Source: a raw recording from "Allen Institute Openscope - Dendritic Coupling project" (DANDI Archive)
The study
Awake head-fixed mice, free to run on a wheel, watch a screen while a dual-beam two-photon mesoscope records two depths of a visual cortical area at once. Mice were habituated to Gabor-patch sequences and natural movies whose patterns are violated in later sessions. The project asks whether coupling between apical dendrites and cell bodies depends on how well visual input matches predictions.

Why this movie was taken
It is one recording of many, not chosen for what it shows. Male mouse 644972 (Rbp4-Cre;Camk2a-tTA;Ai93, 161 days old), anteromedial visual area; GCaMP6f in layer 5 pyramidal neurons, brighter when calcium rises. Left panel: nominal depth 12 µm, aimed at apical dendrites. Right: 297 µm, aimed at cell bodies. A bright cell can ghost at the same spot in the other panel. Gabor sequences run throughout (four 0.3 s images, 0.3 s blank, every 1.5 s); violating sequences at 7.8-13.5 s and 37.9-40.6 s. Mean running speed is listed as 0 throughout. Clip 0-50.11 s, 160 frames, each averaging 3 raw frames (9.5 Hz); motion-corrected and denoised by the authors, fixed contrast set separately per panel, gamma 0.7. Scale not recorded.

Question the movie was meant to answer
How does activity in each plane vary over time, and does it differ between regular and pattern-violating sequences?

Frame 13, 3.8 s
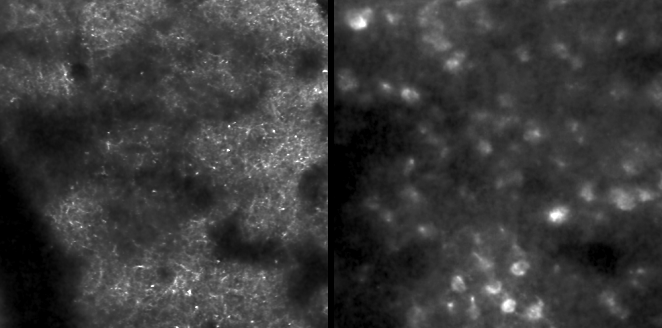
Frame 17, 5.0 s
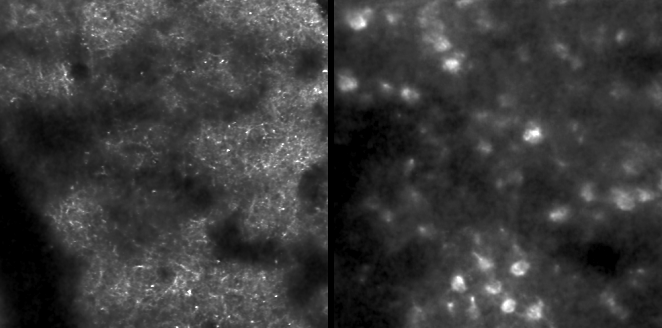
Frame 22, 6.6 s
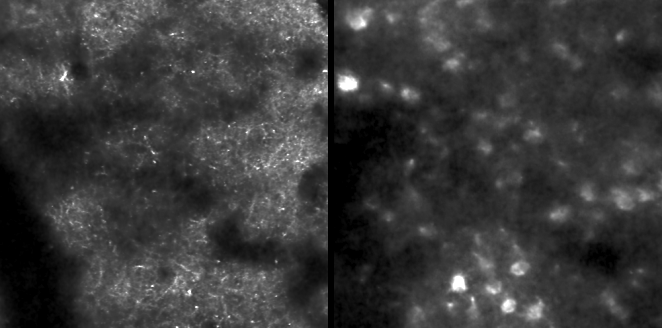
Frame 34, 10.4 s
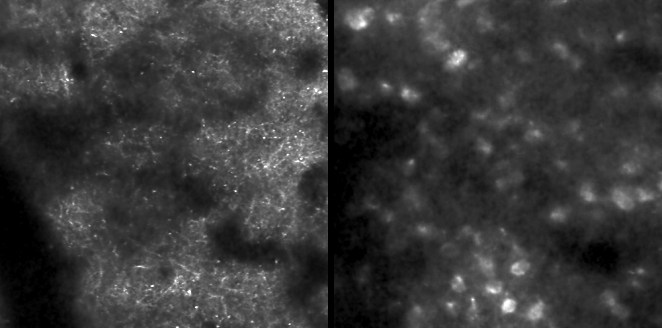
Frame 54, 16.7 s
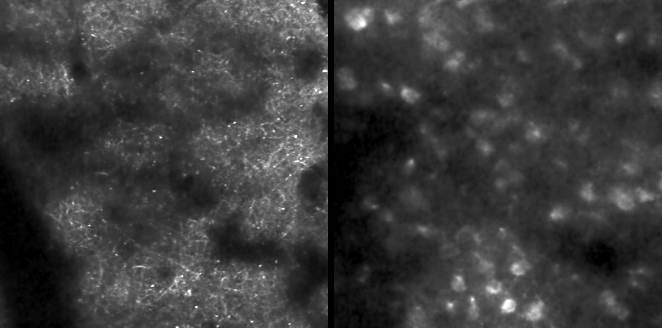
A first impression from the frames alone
One tuft punctum accompanies all three strong bursts of one distant soma. Frames, as recorded in the notes: the punctum rises with the soma at about 3.8, 24.6-24.9 and 28.0 s and declines alongside it. It lies away from the soma's position, so ghosting at the same spot does not explain it. Inference: a tuft branch of that neuron, or shared input. The 24.9 s match occurs during a broad rise, so it counts for less.

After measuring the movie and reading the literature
A surface speck follows one deep neuron's bursts
In one mouse, a tiny bright spot near the brain surface rose with all three strong bursts of one deep nerve cell, and the same cell and spot were again each other's best match in recordings from the day before and the day after, so the spot is probably part of that cell's own far branch, although no connecting branch could be traced.

What could not be tested comes first: no trunk was traced and no full-session trace was available, so that the spot and the soma are one neuron is inferred.

Layer 5 pyramidal neurons send an apical dendrite to the brain surface, where it branches into a tuft. The dataset asks how closely tuft and cell body are coupled. The first reader saw one tuft spot brighten with three bursts of one deep soma. The pixels agree, 3 of 3: soma peaks at frames 13, 80, 91 and spot peaks at 14, 80, 91. With the mesh mean removed it is the best match of some 84,400 tuft pixels (r 0.91), beyond any of 145 time shifts. It stays first without the doubtful 24.9 s burst (r 0.84) and survives local background subtraction (r 0.88). Peaks clip, so amplitudes are unreliable.

Three bursts are weak evidence alone, and other somata had unrepeated partners at r about 0.9. The same mouse was imaged the day before and the day after. At the registered place the match beat every time shift on 3 of 3 days. In reverse, the spot's best deep-plane match fell on this soma on 3 of 3 days. No other location did as well over the three days together. Of 8 other somata active on both other days, none repeated in this way. At the same offset, 12 other detections showed no fixed ghost.

Results against it: the day before holds one soma event, which lit many tuft pixels, and 36 of 145 shifts equalled the whole-panel value. On the day after, 5 of 145 did, and the soma's largest burst gave no distinct spot peak. Distinct matching peaks are 7 of 8 over three days. Outside bursts there is no match. A second candidate branch repeated on one of two days.

The best explanation is a tuft branch of the same neuron lit by whole-cell burst calcium, about 80%. The main rival is another cell sharing its input, about 14%. Author denoising and 3-frame averaging could reshape the transients, but do not readily link distant spots in separate panels; raw data were not available.

I found no paper for this dandiset. The biology is known: Francioni et al. (PMC6974354) showed strong coupling of large somatic and tuft events in traced V1 layer 5 neurons. What is left is one soma-tuft pair, in one mouse, identified by activity in dense tissue across a nominal 285 µm gap and found again over three days. It is a useful handle, not a new phenomenon.

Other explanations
1. Another neuron's dendrite or axon with shared input: about 14%. For: no physical link; missing distinct peak at the soma's largest burst on the day after; early rise the day before. Against: mutual best match in the same place on 3 of 3 days, under Gabors and natural movies.
2. Layer 1 axon bouton of the same neuron: about 4%. Untested; not separable here.
3. Crosstalk: about 1%. A same-spot ghost is excluded by the 63 px distance; for a fixed-offset ghost, 12 other detections (mostly distinct somata) gave only 0.22-0.44 at that offset. A weak match at the soma's own spot in the left panel (r about 0.7) may be a real ghost.
4. Chance from few bursts and many pixels: about 1% after the fixed-position tests on the two other days. In a single clip it would be serious: other somata have unrepeated partners at about 0.9.
5. Global brightening or motion: not the main cause (mesh and ring subtraction, event removal), though the one event of the day before lit many tuft pixels.

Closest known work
Nearest: PMC6974354 (opened in passages), Francioni et al. 2019: semi-simultaneous imaging of soma, trunk and tuft of sparsely labelled, reconstructed V1 layer 5 neurons. Same: large somatic calcium events appear in the tuft, highly correlated. Differs: their cells are traced and planes 170 µm apart; here label is dense, the area is AM, the nominal gap is 285 µm and identity is inferred from activity. What is left as new is only one activity-identified pair found again over three days.
PMC10860604 (opened in passages): same stimulus family and line, but not the same neurons.
PMC10192216 (opened in passages): dendrite ROIs tracked over days, not matched to somata in the passages read.
PMC13537764 (opened in passages): frontal layer 5 tufts and somata over days; no pairing by activity in the passages read.
PMC11677229 (abstract only): tuft-wide calcium spikes tracked longitudinally.

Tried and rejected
Same-spot and fixed-offset ghosts; global brightening; dependence on one burst; clipping; chance, by shifts at a fixed registered place, joint three-day ranking and reverse matching.
Companions: (166,102) repeated the day before (0.82) but not the day after (0.31); (123,318) repeated moderately (0.68, 0.67), only globally registered; (212,64), (97,117), (96,134), (87,29) did not repeat.
Repeat control: 0 of 14 other central detections had their top pixel at the very top on both other days, but only 8 of those 14 had a rise of at least 30 raw units on both days, so the fair count is 0 of 8. This shows specificity, and also that the method finds partners for few somata.
Processing: frames are 3-frame averages of movies denoised by the authors, shrunk and clipped. Averaging blurs timing below 0.3 s, and denoising could smooth or reshape transients. Neither readily links two distant spots in separate panels, but raw data were not available to test that. Only about 50 s per session was seen.
A check crashed part-way and was rerun as a check.

